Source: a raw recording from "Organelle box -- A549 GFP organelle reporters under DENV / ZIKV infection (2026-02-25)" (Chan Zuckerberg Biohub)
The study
Live human lung adenocarcinoma A549 cells, each well carrying one GFP-tagged organelle marker, were imaged in 3D on a spinning-disk confocal in two uninfected wells, a Dengue-virus well and a Zika-virus well. For this marker there are 16 uninfected fields (wells A5, B5), 9 Dengue (C5) and 9 Zika (D5).

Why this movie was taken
It is one uninfected control field, from well B5, in a systematic collection; it was not chosen for what it shows. Left panel: GFP-tagged GOLGA2, a Golgi marker, as a maximum projection that may not span the full cell depth, shown with gamma 0.7; the brightest parts can saturate. Only a minority of cells on this plate appear to carry the tag. Right panel: label-free phase of the same field, one plane, reconstructed from brightfield. Scale 0.352 µm per pixel. Four frames, at 0, 6, 12 and 18 h after the first; cells can move, divide or detach unseen between them. Bleaching, drift and focus are not corrected. Contrast is fixed across the movies of this marker. Fields of one well may overlap and are not independent replicates.

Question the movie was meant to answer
What do the GOLGA2 signal and the cells look like over 18 h without virus, as a baseline for the infected wells?

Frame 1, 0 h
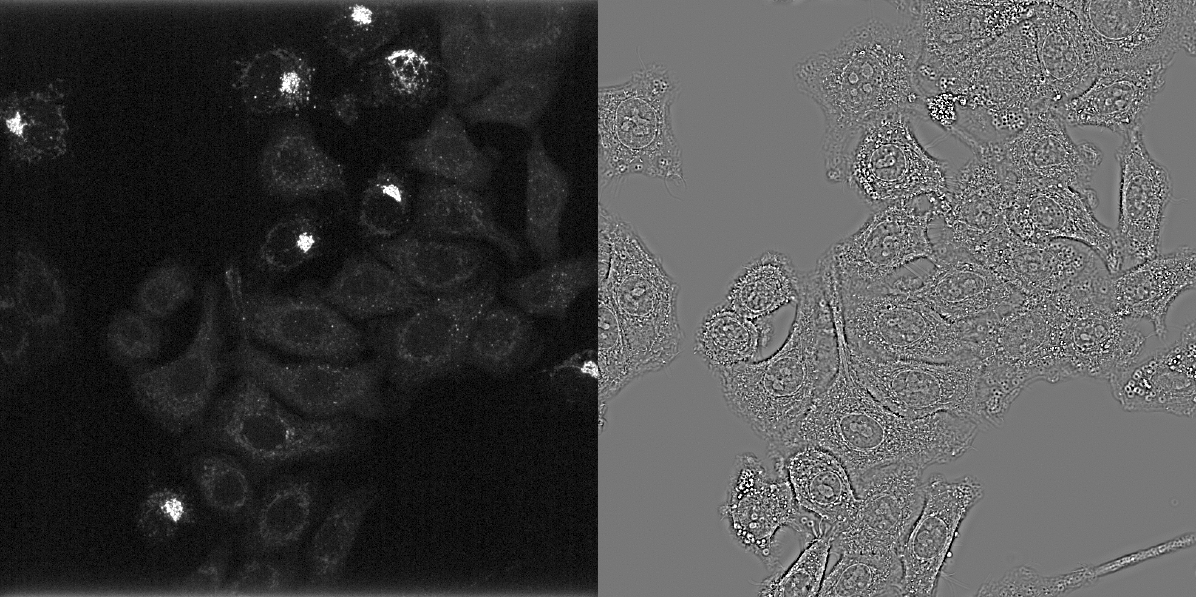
The system is a culture of A549 lung epithelial cells, in which a minority carry GFP on GOLGA2 (GM130), a long coiled-coil protein anchored to the cytoplasmic face of the cis-Golgi. In other work, GOLGA2 helps capture vesicles arriving from the ER and link Golgi stacks into a ribbon, while dynein gathers that ribbon along microtubules near the centrosome; at mitosis the ribbon disperses and later reassembles. Dengue and Zika replicate on ER membranes and send new virions out through the Golgi, so this uninfected field asks how much Golgi shape varies without virus.

At the start, the cells are in interphase-like shape: most are flat and adherent in a loose island, with intact nuclei and visible nucleoli, and free substrate to spread onto. About eight cells express the marker strongly, and most hold it in one compact cluster beside the nucleus, as expected of a centrosome-gathered ribbon. One near the top instead has an open mesh spread over its nuclear region, so Golgi form already varies without virus. Fainter puncta and strands beyond the clusters may be scattered Golgi elements or tagged protein elsewhere. The remaining cells show only dim cytoplasm, probably autofluorescence or very low expression. Two small, rounded neighbours at the island's edge might be recent daughters, but no division has been seen.

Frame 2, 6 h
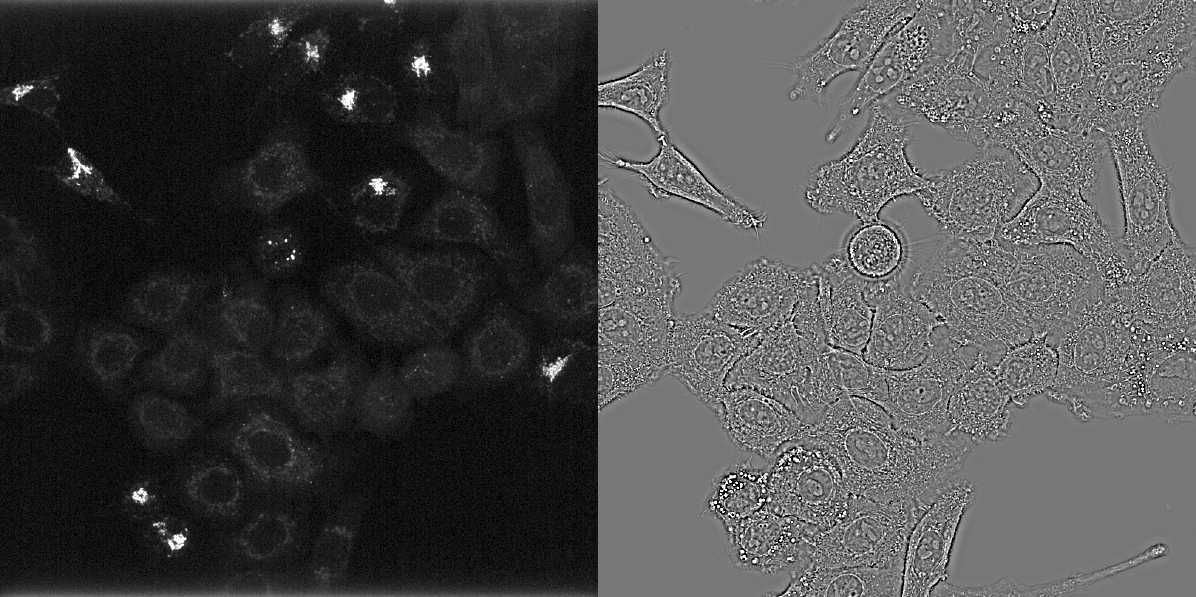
The culture is proliferating, and at least one marked cell is probably in mitosis. Near the site of a flat cell that held one compact cluster at 0 h, a cell is now a smooth sphere about 19 µm across, still tethered by fine retraction fibres, with GOLGA2 in fewer than ten bright puncta. In other work, CDK1 phosphorylates GOLGA2 at mitotic entry; this favours importin-α binding, which blocks the vesicle tether p115 and lets the Golgi vesiculate (PMC6754406). Apoptosis also fragments the Golgi, but this cell shows no blebbing; no chromosome plate is resolved either.

Elsewhere, divisions probably finished unseen. At the upper left, the top and the lower left, single marked cells have been replaced by neighbouring pairs, each cell with its own Golgi, as if daughters had rebuilt ribbons. The top pair lies side by side where one flat cell was, and each Golgi carries at most about half of that cell's signal, as expected if a ribbon was shared out. The upper-left pair is narrow and joined by a thin process, with one Golgi stretched into branched strands. Unmarked cells probably divided too: small, thick-edged neighbours now crowd the island's centre and lower border where fewer, larger flat cells lay. The two rounded unmarked neighbours have apparently flattened, supporting recent division. The open mesh is gone; a compact cluster lies near its site, though identity there is uncertain.

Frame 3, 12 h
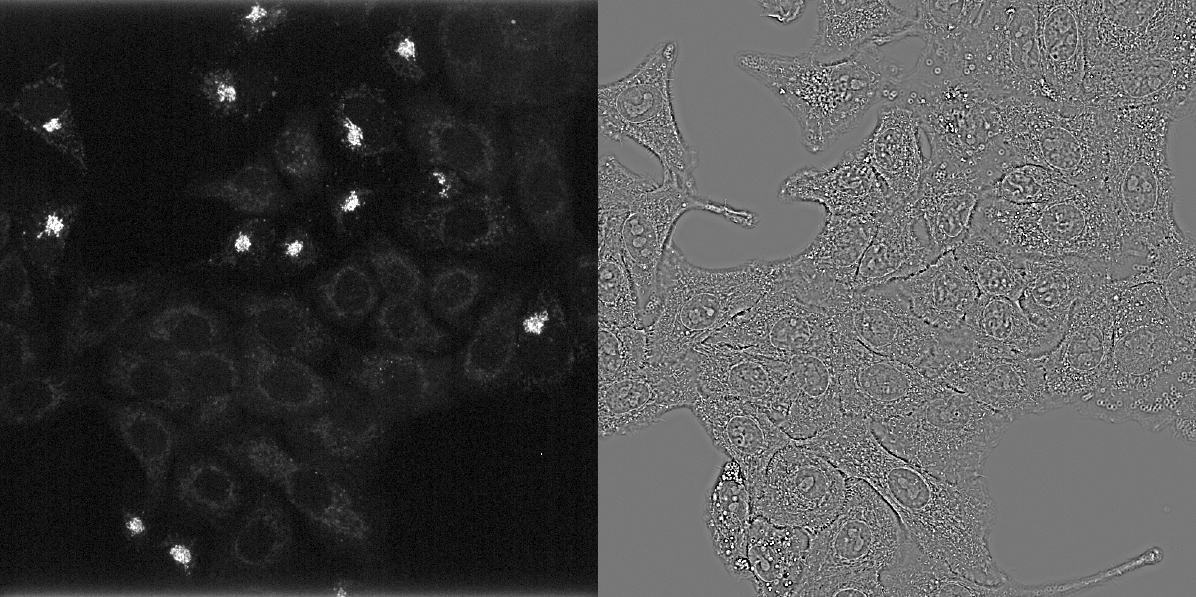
The marked cell that was rounded at 6 h has probably finished mitosis. Near its site are now two flat neighbours, each with one compact GOLGA2 cluster, which strengthens the mitotic reading over apoptosis. Each cluster is at least three times as bright in total as all the puncta of the rounded cell, so most GOLGA2 was probably spread too thinly to see, or outside the projected depth, at 6 h. In other work, dephosphorylation at mitotic exit lets such haze and fragments fuse into stacks and then a ribbon (PMC4679863). Here only the end state is visible: both daughters have rebuilt a Golgi in under 6 h.

A second marked cell probably divided as well. Just to the right, one broad flat cell has been replaced by two small, thick-edged cells with coarsely textured nuclei; one has a compact Golgi and the other a small, patchy one with less than half the signal. The patchy Golgi is therefore probably still reassembling, although unequal inheritance or weak expression is possible.

In the upper-left pair, the narrow cells have spread, and the Golgi that was stretched into branched strands is now a rounded cluster, so its earlier form probably followed cell shape. Unmarked cells probably keep dividing: four smaller cells occupy the area of two large central ones. Growth and spreading have closed gaps within the island. The lower-left pair keeps compact Golgi despite conspicuous vesicles or vacuoles, so vacuolation alone does not indicate infection.

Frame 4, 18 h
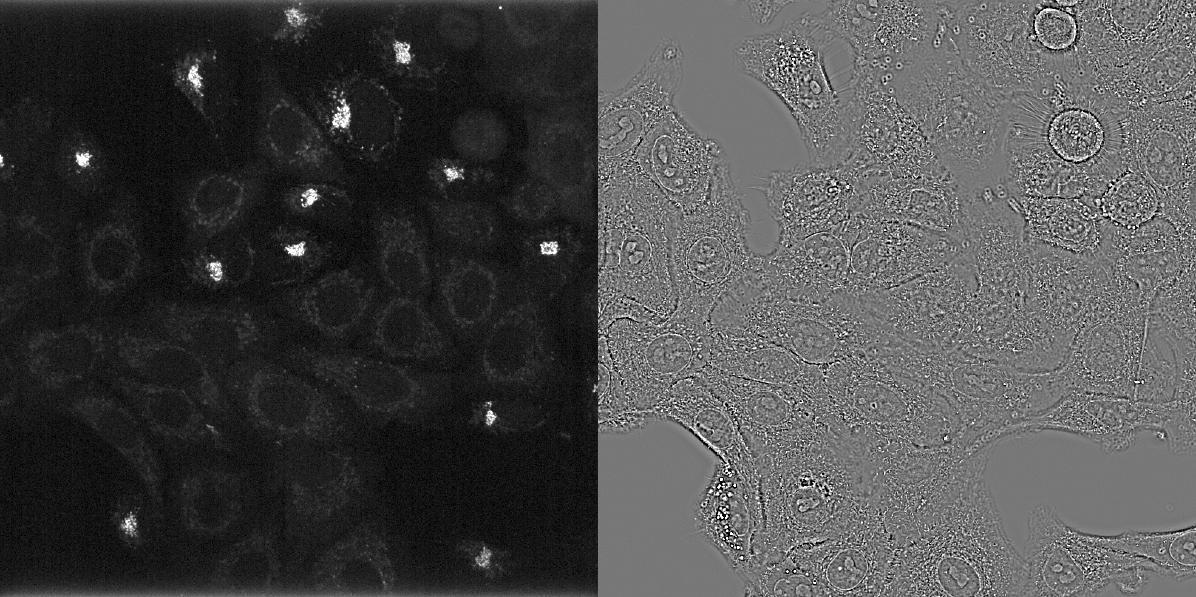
The uninfected island is still proliferating. Two unmarked cells at its upper right are now spheres, probably in mitosis. The lower one keeps radiating retraction fibres, and the faint signal in both fills the whole sphere without the dark nucleus seen in flat neighbours. That fits nuclear-envelope breakdown, although chromosomes are not resolved. Just below, two small, thick-edged unmarked cells lie end to end near the site of one flat cell, probably recent daughters.

The probable daughters of the rounded cell still hold compact Golgi clusters. The small, patchy Golgi to their right is now a single tight block with more signal than at 12 h, which favours reassembly over stable weak expression. One large cell above them keeps the elongated Golgi and perinuclear puncta it already had at 12 h, now more extended, so a looser ribbon can persist in a flat, uninfected cell.

Cells also rearrange. The left-hand cleft has partly closed. At the lower-right gap, where a long process from a cell below the field had lain since 0 h, a marked cell body with a compact Golgi now sits; it probably advanced along that process. On the gap's opposite border, an elongated marked cell now lies, and another marked cell has appeared higher up; where one marked cell was at 12 h, division and migration cannot be told apart. Only one of the vacuolated lower-left pair retains an evident Golgi there; its partner's fate is unseen. The baseline is therefore mostly compact Golgi, with variation from division and cell shape.

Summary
A549 cells gather Golgi stacks beside the nucleus. In other work GOLGA2 supports this by capturing vesicles and linking stacks, dynein pulls them toward the centrosome, and at mitosis phosphorylated GOLGA2 binds importin-α in place of the tether p115, helping the ribbon disperse (PMC6754406). At 0 h eight marked cells were visible, seven with one compact cluster and one with an open mesh. By 6 h a marked cell had rounded up with GOLGA2 in a few puncta, probably in mitosis, and three marked pairs had appeared where single cells had been. By 12 h two flat neighbours with compact clusters lay near the rounded cell's site, probably its daughters; a second marked cell had probably divided beside them, leaving one small, patchy Golgi; and a stretched Golgi had become compact as its cell spread. At 18 h the patchy Golgi had tightened, two unmarked cells had rounded, probably for mitosis, and marked cells had taken new places around the lower-right gap. Marked cells in view rose from 8 to about 12, 14 and 15, consistent with inherited expression, although migration across the field edge contributes.

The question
Partly. In this uninfected field, GOLGA2 sits mainly in one compact cluster beside the nucleus in all four frames, and the cells stay mostly flat, proliferate and fill gaps. Normal variation includes an open mesh (0 h), stretched strands and probable mitotic puncta (6 h), a small patchy Golgi (12 h) and an elongated one with puncta around the nucleus (12 to 18 h). Of three other uninfected fields compared, two each hold a very large cell with widely scattered GOLGA2, and the third holds Golgi curved around nuclei. Other work reports dispersed GOLGA2 in Vero, BHK-21 and mosquito cells 48 h after dengue or Zika infection (PMC8648732), but here dispersal or vacuoles alone cannot indicate infection. By eye, one dengue field held more clumped, vesicle-filled cells than this one, while one Zika field looked broadly similar; no channel shows which cells were infected. The baseline is limited: few marked cells, six-hour gaps that leave identities uncertain, and saturation and uncorrected bleaching that weaken intensity comparison. All the uninfected fields must set the frequencies.

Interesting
1. The rounded cell at 6 h keeps GOLGA2 in discrete puncta, but these hold less than a quarter of the signal of the compact Golgi near its site at 0 h, and the signal returns in both daughters. Its body is no brighter than unmarked spheres. Remnants probably persist as clusters while most GOLGA2 spreads into a haze too faint for a maximum projection, or lies outside its depth. I am moderately sure. Summed full-depth stacks every few minutes with a DNA dye and a second Golgi marker would test this.

2. Faint strands and puncta lie around the nucleus away from the main cluster, clearest at 0 and 18 h. They could be Golgi elements near ER exit sites, or mislocalised tagged protein. I am unsure which; co-staining for SEC31A, ERGIC-53 and endogenous GOLGA2 would help separate these.

3. Conspicuous vesicles or vacuoles recur in the lower-left marked cells from 0 to 18 h, apparently through a division, and in a marked cell at the right-hand edge at 0 and 6 h. They might be lipid droplets, lysosomes, or lamellar bodies, or reflect tag-related stress. I am confident that they recur but not of their identity or cause, since some unmarked cells are nearly as granular. Lipid and lysosome dyes, plus blinded scoring of marked and parental cells, would test this.

